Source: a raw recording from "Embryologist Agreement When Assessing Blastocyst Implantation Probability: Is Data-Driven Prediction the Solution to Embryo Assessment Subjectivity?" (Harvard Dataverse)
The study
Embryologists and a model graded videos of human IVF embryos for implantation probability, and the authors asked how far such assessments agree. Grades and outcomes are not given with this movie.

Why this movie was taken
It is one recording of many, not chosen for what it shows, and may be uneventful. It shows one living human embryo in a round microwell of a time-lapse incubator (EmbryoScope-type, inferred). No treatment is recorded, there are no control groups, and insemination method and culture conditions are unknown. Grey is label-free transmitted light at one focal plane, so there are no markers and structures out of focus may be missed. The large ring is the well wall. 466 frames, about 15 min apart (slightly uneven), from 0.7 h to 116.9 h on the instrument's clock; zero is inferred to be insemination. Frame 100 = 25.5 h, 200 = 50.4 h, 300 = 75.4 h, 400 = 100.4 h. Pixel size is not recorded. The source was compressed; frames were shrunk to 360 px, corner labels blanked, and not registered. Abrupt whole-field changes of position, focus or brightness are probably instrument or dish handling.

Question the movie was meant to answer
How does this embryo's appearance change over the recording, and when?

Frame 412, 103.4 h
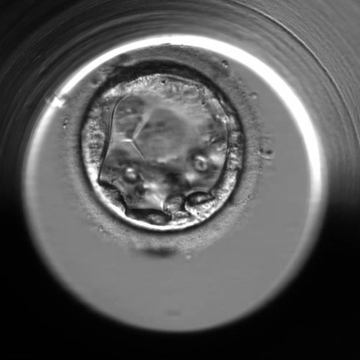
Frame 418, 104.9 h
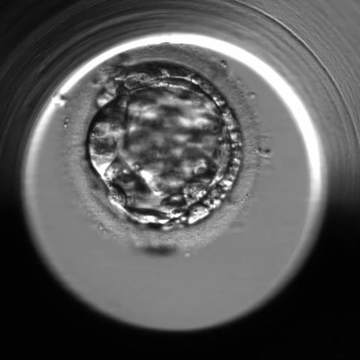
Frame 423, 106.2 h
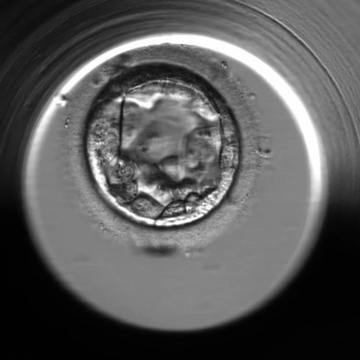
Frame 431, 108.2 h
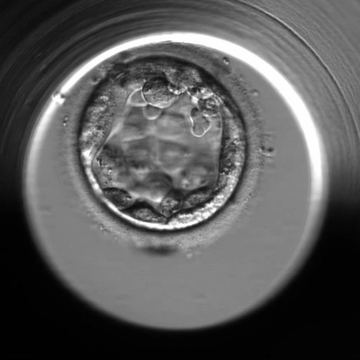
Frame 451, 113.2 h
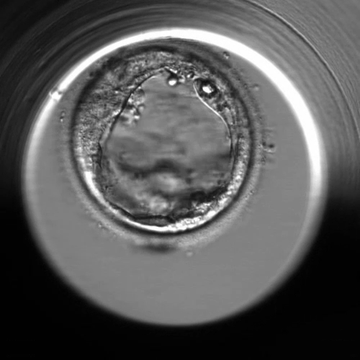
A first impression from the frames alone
Wall cells bulge into the cavity shortly before each of the four late volume losses. Seen: lower cells bulge more just before the 104.9 h collapse. Lobed bodies fill the upper cavity at 106.9-108.2 h, before the 108.7-110.2 h shrinkage. Smooth spheres appear from 110.9 h, before the 111.9 h loss. A row of cells on one flank rounds up between 113.2 and 113.4 h, about an hour before the wall pulls in at 114.4 h. Known: cell rounding in division can briefly break an epithelial seal. Inference: rounding, blebbing or shedding of individual trophectoderm cells may set off each leak, so local cell events would time the saw-tooth rather than a fixed pressure limit. Bulging is frequent in this period, so four matches could be coincidence, and falling wall tension could itself let cells bulge.

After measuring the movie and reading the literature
Embryo wall bulges only loosely precede its collapses
A five-day human embryo lost fluid four times, and in-focus bulges of its wall were seen in the hour before all four losses, but such bulges were also seen in 18 of 27 scored frames away from a loss, so in this embryo they do not demonstrably predict the losses.

The test this claim needs, whether bulges are commoner before losses than at other times, did not support it, and a naive scorer and more embryos were not available. Shifting the four event times around the record gave as large a difference in 17-51% of shifts. With four events, that neither supports a link nor rules one out.

The losses themselves are real. Measured at the inner zona edge, the blastocyst grew steadily to frame 417, then lost about 26% of its sphere-equivalent volume in one 15-minute interval. Three further losses followed: about 23% in steps over 433-439, 13% at 446 and 17% at 454-456. A fitted radius does not depend on image shifts, so handling or splicing is an unlikely cause.

The bulges are also real. They are visible in the hour before 4 of 4 losses, and 10 of 10 scored pre-loss frames had a score of at least 2 of 3; but so did 18 of 27 frames elsewhere. The scorer had already seen the movie, and the single focal plane may hide bulges or make them seem to appear. Site agreement is poor: 0 of 4 clear. The upper lobes at 426-431 arose while the zona was growing and were subsiding when it shrank; the retraction at 437 was at the lower right, although a small round body lay near there at 433-436, which speaks for the reader. The spheres before the third loss look like blebs or fragments (inference). The flank that rounded before the fourth did so as the fitted radius was already falling. No two-daughter division was seen before any of the four. An automated index was lower before losses, but failed its check.

One other movie is suggestive. In GEOQ_374 a wall cell rounds at 447-449, and at 450 two round bodies lie in its place as the embryo shrinks. Seen: rounding, two bodies, shrinkage. Untested: that they are daughters, and that the division caused the leak. It is one event, and at least two other roundings there had no abrupt collapse. The other two movies opened do not test the idea.

The nearest paper opened, PMC11247853, already suggests that rounding of dividing cells may briefly break the seal of the human trophectoderm; PMC13059644 associates collapse with fragmentation. Only the single GEOQ event is left as possibly new. The source paper could not be read; the record does not mention this.

Conclusion, for this one embryo: losses confirmed, bulges confirmed, timing link unproven, cause untested.

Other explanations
(1) Rounding or division of a wall cell opens the seal and sets off at least one of the four losses: about 0.25. For: GEOQ 447-450, 1 event; the mechanism is suggested in print for human blastocysts (PMC11247853); higher pre-loss scores. Against: 0 of 4 DYYX losses show a two-daughter division, although mitosis lasting about 51 min (PMC7618924) should span 3-4 frames if in focus; at least two GEOQ roundings without a collapse. Causation untested.
(2) Falling tension lets cells bulge (reverse order): about 0.2 for event 4, where rounding and the fall in fitted radius overlap; unlikely for events 1 and 3, where bodies were visible while the zona grew.
(3) Size or tension limit: pre-loss radii 87.6, 89.0, 89.7 and 90.5-91.9 px are similar and rise slightly. Not excluded; it can act together with (1).
(4) Focus, handling, splice or compression artefact: under 0.05 for the losses, since fitted radius is insensitive to shifts and regrows gradually. For the bulges it matters more: one focal plane can hide bulges, or bring them into view as the embryo moves, so onset times are uncertain. Well-wall registration was not measured.
(5) Spheres and lobes are blebs, fragments or shed cells rather than rounding wall cells: likely for events 2 and 3 (inferred from smooth, small, changing bodies).

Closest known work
Nearest opened: PMC11247853 (passages). AI and manual study of human blastocyst collapse whose discussion says that cell rounding when dividing cells insert may transiently break paracellular sealing and leak fluid (citing Huang 2016), that debris in the perivitelline space may contribute, and that the mechanism is unresolved. Same: organism and proposed mechanism. Differs: no frame-by-frame link between a named wall cell and a loss in the passages read. Left as possibly new: only the single GEOQ_374 event.
PMC10546075 (opened by passages): meta-analysis; collapse in 37.0% of blastocysts; mechanism unclear.
PMC7618924 (opened by passages): labelled light-sheet imaging of late human embryos; trophectoderm mitosis about 51 min; periodic growth and collapse; no trigger link in the passages read.
PMC13059644 (opened by passages): collapses correlate with increased fragmentation in human blastocysts; per embryo, not ordered in time.
PMC6912163 (opened): mouse lumen expansion; no match to the collapse, rupture, mitosis or tension terms.
PMC6993169 (not opened; abstract): collapse defined as over 50% volume loss. By that definition the zona-based losses here (13-26%) would not qualify, although the zona understates shrinkage where the wall detaches.
From memory, not found in the open search: Chan et al. 2019, mouse, mitotic entry under tension and trophectoderm rupture. A lead only.

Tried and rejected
Circle fit by maximum gradient and a dynamic-programming edge locked onto wrong edges; replaced by a threshold crossing with circle fit. Automated sharp-edge index: lower before losses, against the reader's claim, but it tracks cavity size and failed its check against visual scores. GEOQ edge measure is noisy: 98-101 px at 443-449, 91.8 at 450, but also an unexplained 89.8-90.5 at 454-455; the drop at 450 rests mainly on the images and ray plots. Two-daughter divisions before the four DYYX losses were looked for: 0 of 4. Not run: scoring by a naive observer; the shift test with event 2 placed at 437 instead of 434; a count of every rounding in GEOQ; other movies of the 143, which were not available here. A cavity tracer or chromosome label cannot be had from these data.

